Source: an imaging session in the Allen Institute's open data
# A somatostatin neuron that fires with arousal and is silenced by pictures

Somatostatin (Sst) interneurons in visual cortex are usually described as followers of the scene. They pool the output of nearby pyramidal cells, respond best to large, high-contrast patterns, and return inhibition to the pyramidal cells' dendrites. The neuron described here does nearly the reverse. In front of a blank grey screen it bursts about eight times a minute, nearly always just before the pupil widens. When a picture appears, it loses about four fifths of its activity within about a tenth of a second. If the mouse starts to move while a picture is up, the accompanying burst is held back until the picture has gone.

The cell lay 180 micrometres deep, in layer 2/3 of the anterolateral area (AL), one of the higher visual areas beside primary visual cortex. It was the only neuron whose signal was extracted from this field of view. What follows is therefore a portrait of one cell in one mouse over 75 minutes. It shows what a neuron labelled as Sst can do, and cannot show how many do it.

## The circuit and the experiment

Sst cells and a second inhibitory class, the vasoactive intestinal peptide (VIP) cells, inhibit each other. In primary visual cortex the two have complementary preferences. Sst cells respond at high contrast, whereas VIP cells respond at low contrast and are often suppressed by strong patterns, a suppression that is rare in other classes (Millman et al., 2020, eLife). Experience also matters: Sst cells in layer 4 respond more to a familiar pattern than to a new one (Hayden et al., 2021, Journal of Neuroscience).

The mouse, a seven-month-old male, made the calcium indicator GCaMP6f in its Sst cells and was free to run on a disc. A natural image flashed for 250 ms, followed by a 500 ms grey gap, over and over. Licking when the image changed earned water. About one flash in twenty-five was omitted. This was the mouse's first day with this set of eight images, six of them new and two familiar. Five minutes of grey screen came before and after the hour-long task, and ten showings of a 30-second film ended the session.

The mouse worked for 24 minutes, catching 61 of 82 changes and licking on 2 of 14 sham changes, although it cut short 209 other trials by licking too early. It caught 86% of changes to a new image but only 37% of changes to a familiar one. Then it stopped licking altogether and let the remaining 215 changes pass. The cell thus saw the same images in a working and an idle animal.

Calcium is given as ΔF/F, the rise in fluorescence above the cell's resting level; 1 means a doubling. Because calcium outlasts firing, fast events are described by "drive", the same signal with its slow decay removed. Drive is a stand-in for firing, with 0 at rest and an average of 1.0 over the task. Frames were 94 ms apart, so fine timings are approximate. Bands and bars in the figures are standard errors.

## 1. With nothing to see, the cell bursts just before the pupil widens

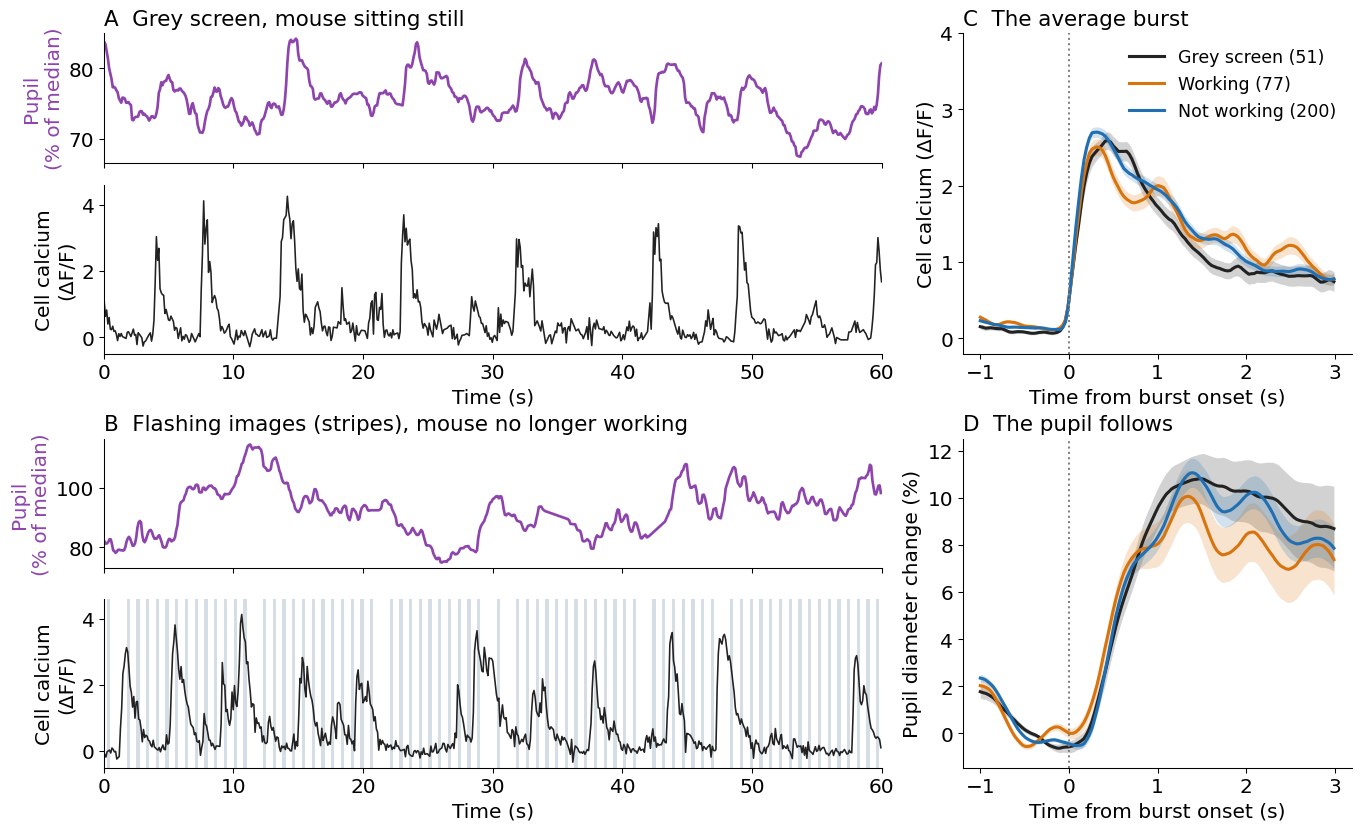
In ten minutes of grey screen the cell produced 81 bursts, meaning calcium rises above 1.5 ΔF/F. A typical one peaked at 2.7 and lasted two seconds. Fifty-one began abruptly from quiet while the eye was clearly visible, and all 51 were followed by a wider pupil, compared with 47% of randomly chosen moments. The pupil began to open about 0.3 s after the burst began and gained 10% in diameter. The link also held in reverse: 42 of 45 sharp dilations came with a burst, where chance would give fewer than half.

The mouse never ran on the grey screen. Some bursts came with a brief twitch of the disc, but 36 of the 51 had no clear twitch, and the pupil still widened by 9%. Even these, averaged together, showed a faint tremor of the disc, so the bursts may mark small fidgets as well as arousal. The face and whiskers were not measured.

Bursts during the task looked like the same events. They had a similar size and shape and were followed by a 9% dilation, whether or not the mouse was working (panels C and D). On held-out stretches of the task, pupil, running and licking together accounted for about a third of the variance in the cell's calcium. The images accounted for 10%, and the two together for 42%.

One likely source is an arousal signal that reaches both cortex and iris. Noradrenergic and cholinergic axons in cortex become active ahead of small dilations in still mice, and the noradrenergic ones track rapid dilations most closely (Reimer et al., 2016, Nature Communications). Superficial Sst cells can be strongly excited by acetylcholine (reviewed by Yavorska and Wehr, 2016, Frontiers in Neural Circuits). Input from motor areas would fit equally well. The cell's lead over the pupil does not make it a cause, since the iris is a slow muscle.

## 2. Every image shuts the cell down

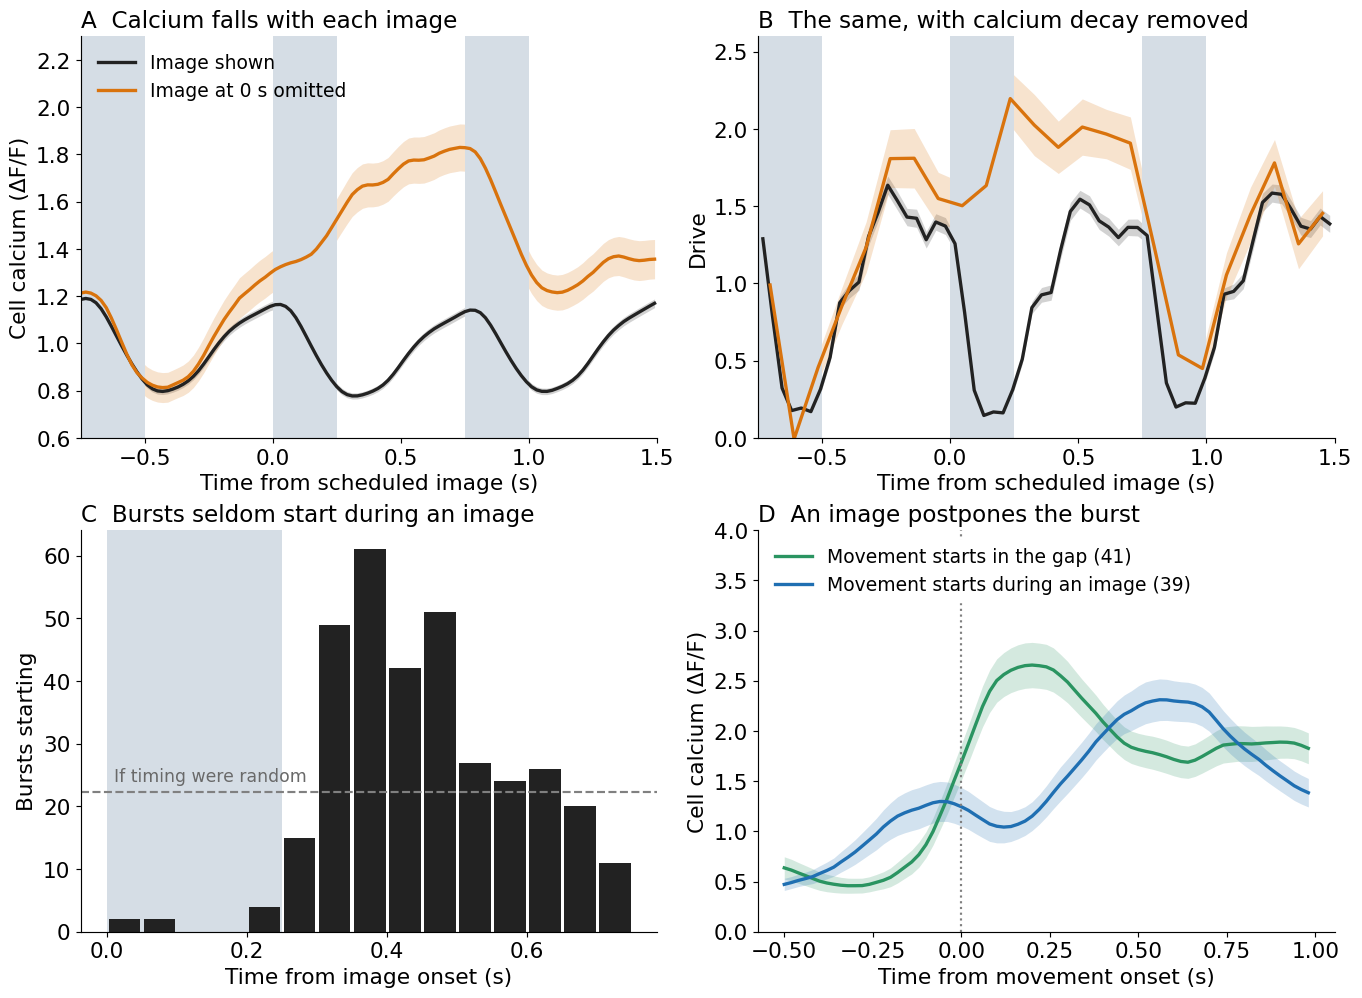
Across 4,612 flashes, drive fell from 1.43 just before the image to 0.23 between 80 and 270 ms after its onset, a loss of 84%. Half the fall was over by about 50 ms. The exact depth depends on how fast calcium is taken to decay, ranging from 69% to 97% over the values tried. The fall itself is plain in the calcium (panel A), and it appeared in 301 of the 303 runs of a repeated image.

All eight images suppressed the cell, by 65% to 96%. Suppression was as deep in a running mouse (85%) as in a still one (83%), and as deep with a small pupil (85%) as with a large one (82%). It needed no experience of the particular picture. During the first runs of the six new images, drive already fell from 1.1 to zero.

Such speed suggests synaptic inhibition recruited by the first wave of visual input, although a sudden loss of excitation would look the same in calcium. VIP cells are the obvious candidates, because they inhibit Sst cells and are driven by new images in this task (Garrett et al., 2020, eLife). One result goes against that simple account. In the same study familiar images suppressed VIP cells, yet the two familiar images here still suppressed the Sst cell, by 65% and 92%. Perhaps VIP cells treat familiar images differently when they are mixed with new ones, or another interneuron does the work.

## 3. An image postpones or interrupts an arousal burst

The two influences sometimes collided, and the image won. Of 334 bursts that arose from quiet during ordinary flash cycles, only 7 began in the suppressed period. That is 2% of bursts in a quarter of the time (panel C).

Part of this timing belongs to the mouse, which tended to start moving just after a flash. The telling cases are the movements that began at other moments. When the mouse started to move well into the grey gap (41 times), the cell's drive was 5.8 in the first 100 ms, and calcium peaked 0.23 s after the movement began. When it started during an image (39 times), drive was only 0.3, and the peak came at 0.54 s, after the image had gone (panel D). In about a third of these cases the burst had begun just before the image, which split it in two. The pupil widened by 11% for both kinds of movement.

Judged by the pupil, the arousal was just as large, and only the cell's response was held back. The likely explanation is that the excitation outlasts a flash, so that it is still there when the inhibition lifts. The flashes change when the cell fires far more than how much. Its mean calcium was 1.00 ΔF/F in the later part of the task and 0.96 on the grey screen that followed.

## 4. When an image is omitted, the cell stays on

On the 190 omitted flashes, calcium climbed to 1.74 ΔF/F, against 0.96 at the same moment after a real flash. This resembles a signal of surprise, but most of it is simply the absence of suppression. Drive did not dip when the image was due, so the usual fall is caused by the picture and is not an anticipation of it. Nor did drive ramp steadily towards the next image. It levelled off near 1.9 until that image cut it down (panel B above). The plateau was similar in the working and the idle mouse (2.1 and 1.9). The pupil was about 2% wider than after a real flash, roughly the amount by which each flash normally narrowed it.

A smaller part remains unexplained. The plateau was 0.5 above the usual level late in a gap (95% interval 0.3 to 0.7), and twice the level on the later grey screen. Measured against the gaps just before those same omissions, however, the excess was only 0.25 and not distinguishable from zero. Continued recovery or rebound from inhibition could produce it. A modest response to the missing image cannot be excluded.

## 5. The cell tells images apart by how soon it recovers

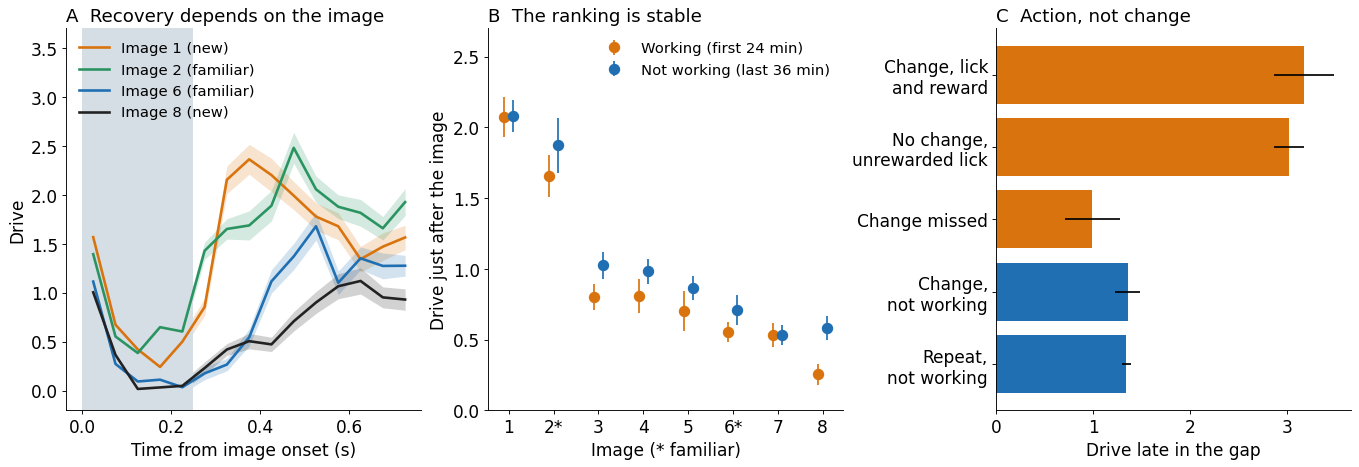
Although every image suppressed the cell, some released it much sooner than others. Drive regained half its usual gap level about 230 to 260 ms after the onset of the two least suppressive images, roughly as they disappeared. After the most suppressive image this took about 480 ms. In the 200 ms after the picture vanished, drive ranged from 0.45 to 2.08, more than fourfold. The images are numbered in the figure by this measure.

The ranking was very stable. The eight values correlated at 0.98 between the working and idle periods. Any two quarters of the hour agreed at 0.86 or better. Allowing for pupil, running, licking and gaze left the ranking intact. Novelty did not obviously organise it: the two familiar images came second and sixth, and new images held both ends.

Image 1 may add excitation of its own, or provoke a rebound. In the idle mouse, drive shot to 4.5 as this image disappeared on its first flash after a change. Later repeats gave 1.9, no more than an omission. Those first flashes also widened the pupil by about 5%, so arousal may contribute, and the effect was absent in the 12 such changes during the working period.

A plausible arrangement is that the cell receives broadly tuned, fast inhibition along with more selective, slower excitation from pyramidal cells. Their balance would set the moment of recovery. Whatever the wiring, an hour of exposure to the new images did little to alter the ranking.

## 6. In the task, the cell fires when the mouse moves, rewarded or not

After a correctly detected change, drive late in the gap reached 3.2, against 1.0 after the changes the working mouse missed (panel C). Reward was not the reason. On 150 occasions when the mouse began licking at an unchanged image and got nothing, drive reached 3.0. Change alone was generally not enough either. In the idle mouse, drive at that moment was 1.35 after changes and 1.34 after repeats.

The burst followed the body more closely than the tongue. On 57 of the 61 detected changes the mouse jolted the disc, and disc speed and drive peaked together, 0.56 s after the change. That is too late to inform the choice, since the first lick came at about 0.38 s. Between 1.5 and 3 s the mouse was licking about six times a second but hardly moving the disc, and drive had fallen back to 0.85. When movement lasted, so did the activity. Across 32 bouts of running longer than five seconds, drive averaged 1.4 in both the first and the last two seconds.

When the mouse quit, its running fell from 39% of the time to 3% and its pupil narrowed by 13%. Yet the cell's average did not move: 1.01 ΔF/F before and 1.00 after, with 8.8 and 9.3 bursts a minute. The equal averages hide a shift. Running raised drive about threefold in both periods, but for the same locomotion the cell was about half as active in the first.

This difference grew gradually, with no clear step when the mouse quit. Drive during running was 0.85 in the first five minutes of the task, 2.1 in the last five minutes of work, and 2.4 in the idle mouse's few runs. In the still mouse it climbed from 0.1 to 0.5 during work and reached 0.95 in the task's last twenty minutes. Resting fluorescence varied by only about 10%, so optical drift is an unlikely cause. An inhibition that fades with the images' novelty or the mouse's motivation could explain the climb, but one session cannot separate these from the passage of time.

## 7. A continuous film keeps the cell quiet for seconds

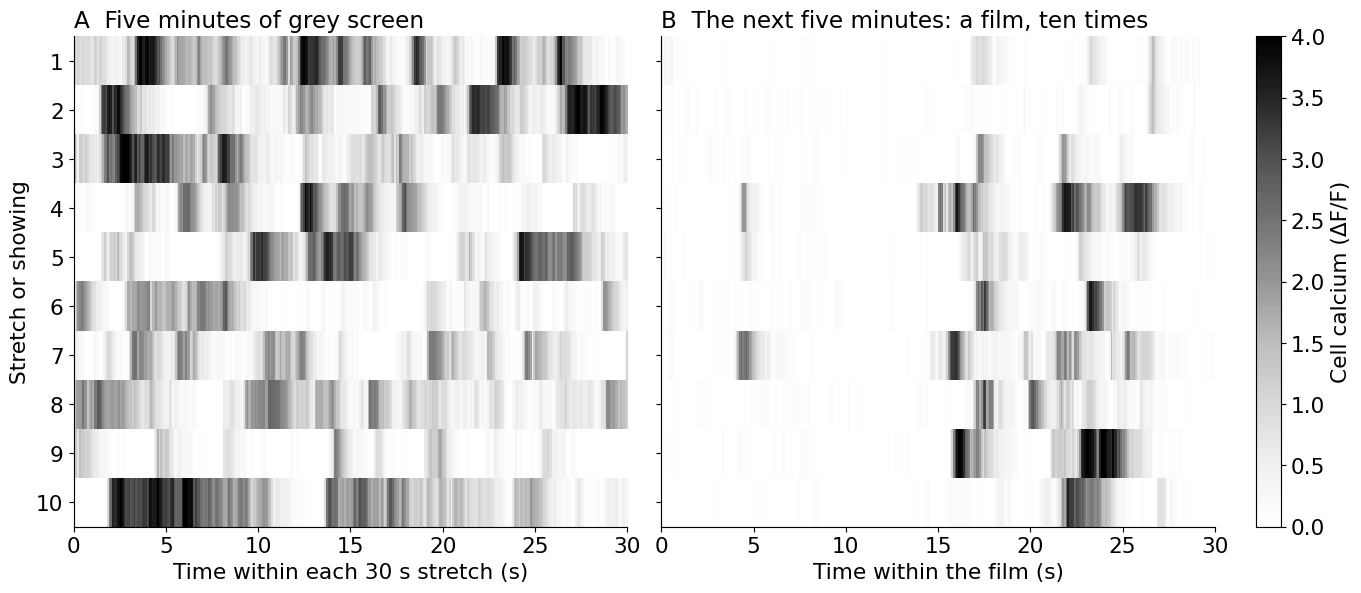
If pictures suppress the cell, a film with no grey gaps should suppress it most, and it did. Mean calcium fell by 71%, from 0.96 ΔF/F on the preceding grey screen to 0.28. Bursts fell from 7.8 to 3.4 a minute. Lower arousal may explain some of this, but probably not all: on the opening grey screen, with an equally small pupil, the cell averaged 0.63.

The silence followed the film's content. From about 6 to 14 s into the film the cell was silent on all ten showings, whereas only 1 to 4% of equally long stretches of grey screen were silent. Activity escaped between 14 and 28 s, and on three showings near 4.5 s. The averages of odd and even showings correlated at 0.84, but single showings at only 0.31, because the escapes varied greatly. The clear bursts among them were again followed by a 10% dilation. But only 9 of 22 sharp dilations now came with a burst. Some of the others may have been reflexes to changes in the film's brightness.

The suppression can therefore last for many seconds and is not merely a reaction to sudden onsets. Probably certain scenes relax it, and arousal determines how strongly the cell fires in those openings.

## How far the recording can be trusted

The clocks agree: stray light from the film appeared in the first imaging frame after its logged start. Surrounding tissue cannot account for the bursts, because it brightened only about 3% as much as the cell body. Brain movement in the imaging plane was no larger during bursts than at other times. Movement in depth was not measured, but it would hardly produce image-specific silences in a still mouse.

The field was dim, and about 5% of frames, a quarter during the film, could not be aligned and were bridged. These failures came mostly when the cell was already dark. Flashes free of them showed the same suppression (83%). The largest bias is selection, since an unusually active cell is the one most likely to be found in a dim field.

## What kind of cell is this?

The tie to movement is not unusual: on a grey screen, running excites most Sst cells in primary visual cortex (Dipoppa et al., 2018, Neuron). Suppression by strong stimuli and activity in the gaps, however, are usually credited to VIP cells. In this task VIP cells behave that way with familiar images and switch to being excited by new ones (Garrett et al., 2020). This cell was suppressed by both.

Its identity rests on a genetic label, which is imperfect. In this Sst line, about 6 to 10% of labelled neurons in most cortical areas and layers are parvalbumin cells, though only 3% in layer 2/3 of primary visual cortex (Hu et al., 2013, Frontiers in Neural Circuits). There is a partial precedent among Sst cells. In layer 2/3 of whisker cortex they fire at rest and fall silent when the whiskers are stimulated, but also when the mouse whisks (Gentet et al., 2012, as reviewed by Yavorska and Wehr). In visual cortex, the Sst subtypes most active in alert states appear to be Martinotti cells, whose axons rise to layer 1 (Bugeon et al., 2022, Nature).

The rest is a guess. If this is a Martinotti cell, it inhibits the upper dendrites of AL pyramidal cells whenever the mouse stirs and there is little to see, and lets go as soon as a picture arrives. Those dendrites receive feedback from other areas. The cell could thus keep arousal and movement signals from exciting its targets on their own, while allowing the same signals to strengthen a real visual response.

